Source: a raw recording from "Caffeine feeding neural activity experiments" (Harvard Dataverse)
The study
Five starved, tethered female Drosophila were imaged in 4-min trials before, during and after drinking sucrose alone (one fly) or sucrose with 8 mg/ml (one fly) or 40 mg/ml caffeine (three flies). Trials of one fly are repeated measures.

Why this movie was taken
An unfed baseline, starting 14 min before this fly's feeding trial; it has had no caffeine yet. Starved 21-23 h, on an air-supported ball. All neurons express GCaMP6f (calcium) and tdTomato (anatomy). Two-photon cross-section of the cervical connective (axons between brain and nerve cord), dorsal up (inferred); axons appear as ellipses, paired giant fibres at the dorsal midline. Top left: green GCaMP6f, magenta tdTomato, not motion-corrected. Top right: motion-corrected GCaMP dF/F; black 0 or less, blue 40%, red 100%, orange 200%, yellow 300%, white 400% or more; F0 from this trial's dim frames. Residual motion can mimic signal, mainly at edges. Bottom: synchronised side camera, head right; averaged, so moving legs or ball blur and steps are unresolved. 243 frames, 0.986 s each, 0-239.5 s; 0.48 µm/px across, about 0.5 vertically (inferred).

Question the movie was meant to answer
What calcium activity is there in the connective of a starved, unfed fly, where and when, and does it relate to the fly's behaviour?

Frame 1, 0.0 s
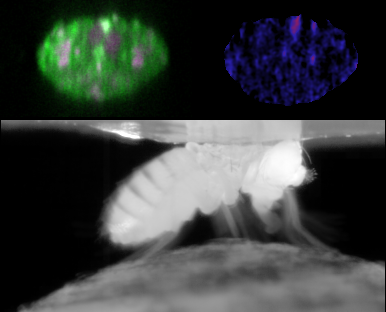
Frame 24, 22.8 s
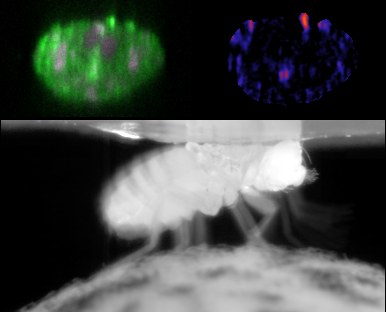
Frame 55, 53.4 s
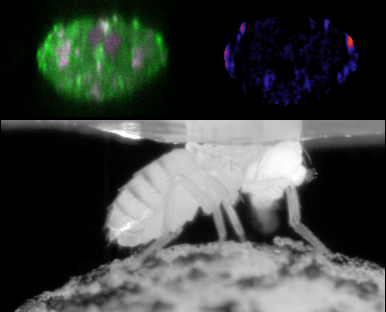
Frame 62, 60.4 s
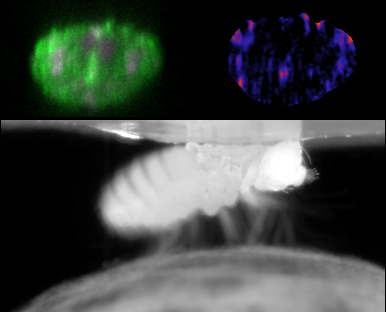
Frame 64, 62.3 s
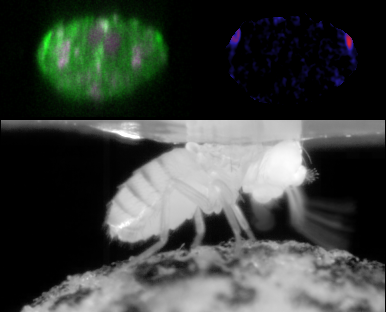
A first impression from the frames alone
Two kinds of ball-moving state: one with the ventromedial pair, one without it but with the dorsal-midline bundle. Seen: in several frames the ball is strongly blurred but the ventromedial pair is missing or buried in speckle. These include 0.0, 47.5, 157.4 and 211.8 s. In the first three the abdomen is low and sharp and the forelegs are fairly straight; in the fourth it is curled. The proboscis is at least partly out at 0.0 and 211.8 s, and the dorsal-midline bundle is raised at 0.0, 157.4 and 211.8 s. When the pair is strong (33.6, 60.4, 76.2, 112.8, 150.4, 170.2 s) the abdomen is usually raised or blurred and a foreleg is often folded under the head. The curl period, with a moving ball and a mostly silent pair, may be an extreme of the first state rather than a special exception. Inference: the pair may report one locomotor mode, such as forward stepping, while the other mode is backward walking or pushing against the ball. Established: distinct descending pathways for forward and backward walking are known in Drosophila. This would qualify the notes' reading that the pair follows stepping in general. Frame averaging, focus shift and the choice of sampled frames could create part of the split.

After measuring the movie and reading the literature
Walking-linked nerve pair sometimes weak during ball motion
In one fly, a pair of nerve fibres that usually brightens when the ball moves was weak in only a few ball-moving moments (2 of 64 strongly blurred frames away from the start of a bout and the curled posture), some with a brighter bundle at the top midline; the calcium change looks real but graded, and walking direction could not be read in the fastest frames.

The claim needs three tests: that the signals are calcium, that ball-moving frames form two states, and that the states differ in walking direction or pushing. The first passes with caveats, the second is weak, and the third cannot be run in the fastest frames and found nothing in slower ones.

The reader's frames show the contrast. In 1, 49, 160 and 215 the ventromedial pair reads 0.00-0.13 above background and the dorsal-midline cap 0.27-0.42; in six strong-pair frames they read 0.41-0.53 and 0.00-0.06. In eleven frames with a low pair and high cap, the cap gains 26% in green and 1% in tdTomato. The connective slides whenever the pair is strong, so displacement remains a contributor.

The pair is weakened more than absent: green/red 1.40 in frame 49 and 1.24 in 160, against 1.59-1.73. Two of 75 strongly blurred frames outside the curl reach resting level, both at a bout opening. Of 64 away from bout openings, two (49, 84) are clearly low, against six of 11 at openings, where one-second averaging mixes still and moving time. Two-component fits are weakly favoured in strongly blurred frames, more so with slow frames. The curl has a reduced pair without, on average, a raised cap.

Direction was estimated by fitting each smeared frame as a moved copy of its sharp neighbour, valid to 80 px of travel but not 150. Pair activity was 0.20 in 22 leftward and 0.21 in six rightward fits, p 0.76. An earlier looser selection gave p 0.018 in favour. Two other flies showed no relation.

Across flies, low-pair strongly blurred frames recur in the fed sucrose fly (8 of 96) but not the low-caffeine fly (0 of 21), and the opposition with the cap recurs in neither. The cap tends to follow the pair by 2-5 s in three movies, but this is weak here after red normalisation, and red follows the pair where the lag is strongest.

The source paper does not treat this in the text read. The nearest precedent is the dorsal moonwalker ascending pair, active when flies push down on the ball; divergent activity within walking and rest-encoding axons near the giant fibres are also known. My reading, for this fly, is a graded motion-related signal plus a separate dorsal one. Cause, cell identity, pushing and stepping are untested; the deposited treadmill data would decide.

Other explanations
1. Two discrete locomotor modes, VM forward stepping and DM backward walking or pushing: about 20%. The needed test, direction in the fastest frames, could not be run. Where it could be run it gave no support: smear fits to a sharp neighbour recover the synthetic sign in 100% of cases up to 80 px per frame and fail at 150 px; with r2 over 0.5 and over 5 px, 22 leftward fits VM 0.20, 6 rightward fits VM 0.21, p 0.76. Rightward frames 86, 116, 139, 167 have VM 0.29-0.32, but 12 and 99 have 0.03 and 0.01. A looser selection gave p 0.018 in favour, which was lost when near-still frames were excluded. No direction relation in two other flies (rho 0.09, 0.02). Ball yaw also moves the surface sideways, so left/right is a proxy. For: the opposition in this fly; two-component fits; sucrose-fly frames 154 and 198.
2. Leg push-down with dorsal moonwalker ascending neurons: about 15%. For: dorsal place, fast ball movement, extended legs by eye. Against or untested: identity, left-right pairing and leg force not measurable.
3. Frame averaging, displacement or focus as the whole account: about 10%. Red is flat, but VM follows displacement, part of the DM drop is also in red, and averaging explains part of the bout-opening cases.

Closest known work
Nearest: PMC6197219 (Chen 2018, opened in passages). Same preparation and plane: a dorsal MAN pair is active in rapid anterior-posterior ball rotations when the fly extends all six legs to push down; MDNs become active before backward walking. Same: a dorsal signal with brief ball movement apart from ordinary walking. Differs: identified cells, no ventromedial pair. Left as new: only the joint description in one pan-neuronal fly, and the DM-after-VM order.
PMC9605690 (Aymanns 2022, opened in passages): walking-encoding descending axons dorsal, head-grooming ones ventral including prominent lateral and medial-ventral pairs, rest-encoding ones medially near the giant fibres; population activity diverges within walking, with turning strongly encoded; backward walking too rare and brief to analyse. Differs: here the ventromedial pair follows ball movement and is silent in near-still foreleg-waving frames 13-21; whether it is the same pair is unknown.
PMC10076225 (Chen 2023, opened in passages): ascending neurons separately encode walking, resting, turning and proboscis extension; MANs pushing and backward walking. Differs: sparse lines.
PMC9411199 (Hermans 2022, opened in passages): data source.
PMC7710706, PMC11446846 (search abstracts only): backward-walking and halting circuits.

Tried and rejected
Pure motion artefact: not supported by red, but not excluded as a contributor. Forward/backward split: p 0.018 lost on excluding near-still frames, absent in two other flies, untestable in the fastest frames. Connective displacement as sole cause: frames 13-21 argue against the sideways part only. Clean two-state VM in strongly blurred frames: only weakly favoured. Abdomen height: small difference. Curl as an extreme of the DM state: DM not raised on average. VM-DM opposition as a general rule: absent in two other flies. Peak cross-correlation of ball texture was ambiguous for fast frames and replaced by smear fitting.

